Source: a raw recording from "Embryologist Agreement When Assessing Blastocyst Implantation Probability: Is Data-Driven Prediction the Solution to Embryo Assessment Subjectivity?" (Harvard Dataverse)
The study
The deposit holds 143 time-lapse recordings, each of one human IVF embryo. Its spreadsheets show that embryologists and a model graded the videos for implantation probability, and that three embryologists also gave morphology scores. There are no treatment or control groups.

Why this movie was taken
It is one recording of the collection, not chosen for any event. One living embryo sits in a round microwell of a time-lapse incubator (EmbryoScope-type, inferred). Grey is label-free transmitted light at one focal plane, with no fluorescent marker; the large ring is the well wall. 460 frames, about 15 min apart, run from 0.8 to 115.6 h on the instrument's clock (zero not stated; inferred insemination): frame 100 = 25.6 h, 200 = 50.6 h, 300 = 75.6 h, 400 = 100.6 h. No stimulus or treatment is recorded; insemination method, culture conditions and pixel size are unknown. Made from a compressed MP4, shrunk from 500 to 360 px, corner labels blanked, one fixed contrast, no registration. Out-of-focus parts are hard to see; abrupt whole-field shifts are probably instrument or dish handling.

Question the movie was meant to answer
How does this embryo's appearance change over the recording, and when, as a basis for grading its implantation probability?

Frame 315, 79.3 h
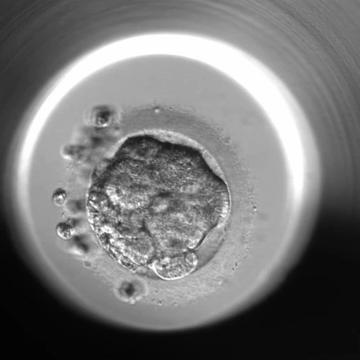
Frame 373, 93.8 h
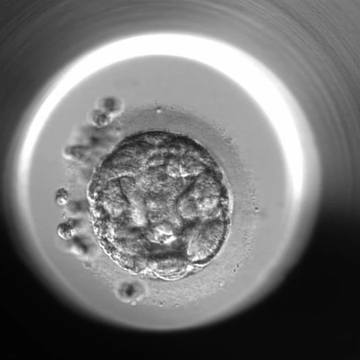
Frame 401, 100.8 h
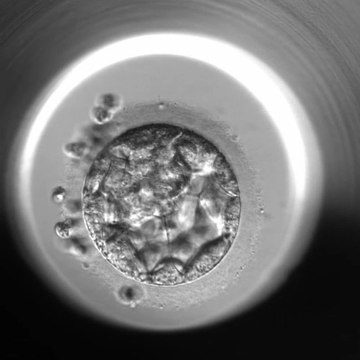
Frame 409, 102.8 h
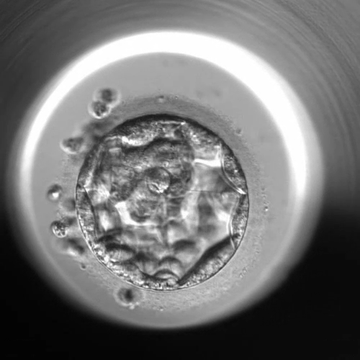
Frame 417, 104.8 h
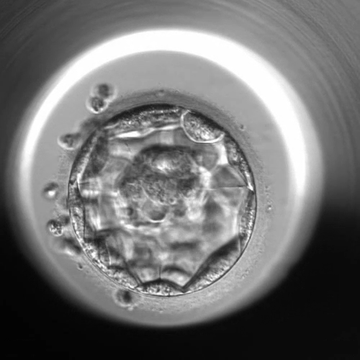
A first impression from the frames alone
Loosening episodes recur roughly every 12 h, possibly paced by semi-synchronous division rounds. Seen: cells are round and deeply cleft at about 74-76 h, bulge again at 82.6-84.1 h after compaction, and bulge again at 95-96 h after transient gaps. Expansion then stalls at 107.4-107.9 h, just after a candidate trophectoderm division. Inference: the spacing is roughly 10-12 h, a plausible cell-cycle length, so mitotic rounding may periodically weaken adhesion or the seal until the epithelium can divide without opening. The notes explain single episodes by division but do not link them as a rhythm. Four loosely defined events in one embryo could be coincidence.

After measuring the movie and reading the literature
Embryo loosens once after compaction; rhythm not shown
This human embryo tightened into a smooth ball, came apart for about two hours, probably as cells divided, and closed again; only one of the four proposed loosening episodes fits that description, so a 12-hour rhythm is not shown.

The proposal is that this embryo loosens about every 12 hours because its cells divide in rounds. The decisive tests, chromatin and junction labels and blinded scoring of many recordings, could not be run, and outline roughness failed technically. I used interior edge contrast ('cleft score') and registered motion, here and in three other embryos.

Of four proposed episodes, one is an open-and-reclose. After the activity and apparent divisions at 64-68 h the embryo stays lobed until about 77 h, then compacts into a smooth ball. From frame 327 (about 82.3 h) cells protrude; by 83-84 h it is a cluster of bulging cells; by about 85 h it is smooth. The score goes from 4.8 to 5.7 and back to 4.9, and motion peaks at 82.8 h. Decompaction is seen; division is inferred from apparent new borders, without a cell count, and causation is untested.

The other three differ. At 74-76 h the embryo has not yet compacted, so there is nothing to loosen. At 95-96 h the score is no higher than its neighbours and cavities confound it, though motion is raised from 93 to 100 h and a small score peak sits at 93.6 h. At 105.5-108 h expansion slows from 7.3 to about 3 px/h and then jumps to 12.8 px/h while trophectoderm cells appear to divide; a half-hour stop is not resolvable.

Spacing is unsettled. The claimed centres are 8.4, 12.1 and 12.1 h apart; score peaks 8-10 h; smoothed motion peaks 15-16.5 h, the last being the top of a plateau. Motion autocorrelation is 0.02 at 12 h here, and no period beats red noise in any of four embryos (p = 0.42, 0.67, 0.96, 0.74), in a low-power test. Against my reading, late peaks in VBLI_233 and QQBV_283 are 8-15 h apart, as division rounds might be, but neither embryo was smoothly compacted, so these are not loosening episodes. TYPJ_227, the one testable comparison, apparently divides inside its compact morula with mild bulging only.

The solid part is known. Hur and colleagues (PMC9883889) found decompaction and re-compaction in 168 of 281 human morulae; of those, 17.8% had multiple episodes and 28.5% an association with further division. Only the rhythm would be new, and this single embryo does not establish it. The record mentions neither; the source paper was not available. Selecting times from still frames may have created the regularity.

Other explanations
1) A loosening rhythm paced by semi-synchronous divisions. For: in this embryo events (b), (c), (d) are 12.1 h apart if the chosen times are accepted; cleft peaks at 8-10 h; raised motion at 93-100 h; late peaks in VBLI_233 (motion 82.5, 95.3, 104.5, 115.3 h; cleft 86.5, 96.8, 106.3, 114.6 h) and QQBV_283 (cleft 73.8, 85.8, 98.6, 113.3 h) are 8-15 h apart. Against: only 1 of 4 events is an open-and-reclose; the two scores disagree on the interval; no motion period beats red noise in 4 of 4 embryos. Those late peaks may reflect division or cavitation rather than loosening. About 10%.
2) Decompaction at 83 h independent of mitosis. For: most decompacting embryos in PMC9883889 had no associated division. Against: apparent new cell borders in the same frames. About 35%.
3) Focus, rotation or handling artefact at 83 h. Against: background motion flat, protrusions at several sites of the perimeter over 8 or more successive frames. About 3%.
4) The expansion stall is measurement noise. Slowing exceeds fit error, but a true stop is unresolved. About 50% that no true stop occurred.

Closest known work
Nearest, opened in passages: PMC9883889 (Hur 2023). Same: EmbryoScope recordings of human embryos; decompaction and re-compaction defined as independent blastomeres becoming visible after compaction. 168 of 281 morulae (59.8%) had at least one episode; of those, 17.8% had several and 28.5% had it associated with further cell division. Differs: the passages read report no interval, rhythm or link to blastocyst expansion. What is left as new is only the proposed rhythm and its extension to expansion, which is not established here.
PMC10772106 (opened in passages): human morula compaction, cleavage anomalies, ploidy; no decompaction timing in the passages read.
PMC7571684 (opened in passages): fourth-division order and inner cell mass fate; no loosening in the passages read.
PMC7132200 (abstract only): Drosophila epithelial cells downregulate E-cadherin as they round for mitosis; analogue in another tissue.
PMC6521525 and PMC13124717 (abstracts only): compaction and outcome.

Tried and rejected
Outline roughness, the check the first reader asked for, failed: the trace jumped between embryo edge and zona, so that test is unmet. Its diameter failed after about 106 h and was replaced by a circle fit, noisy by about 2 px. The 'empty space' fraction was confounded by expansion. The coarse-edge score follows compaction here and in TYPJ, but cavities confound it after about 91 h. Motion includes rearrangement as well as division; its fixed central disc no longer covers the trophectoderm after expansion and the background rises after about 100 h, so it cannot test the 107 h event and weakens the autocorrelation. In QQBV_283 the background also rises with motion near 77 h. TYPJ_227 was resampled from 629 to 480 frames and its motion trace is jittery. The periodicity test used motion only, not the cleft score, over about 48 h, so it has little power. Search quota ran out before a mouse blastocyst leakage query.
Raw-data limits: one focal plane, 15 min steps, compressed video. A cell rotating into focus could change interior texture, so the 95 h event is vulnerable; it is unlikely to create the perimeter protrusions at 83 h. There is no projection or averaging in the movie. Choosing four times by eye from still frames could itself have produced the apparent regularity.

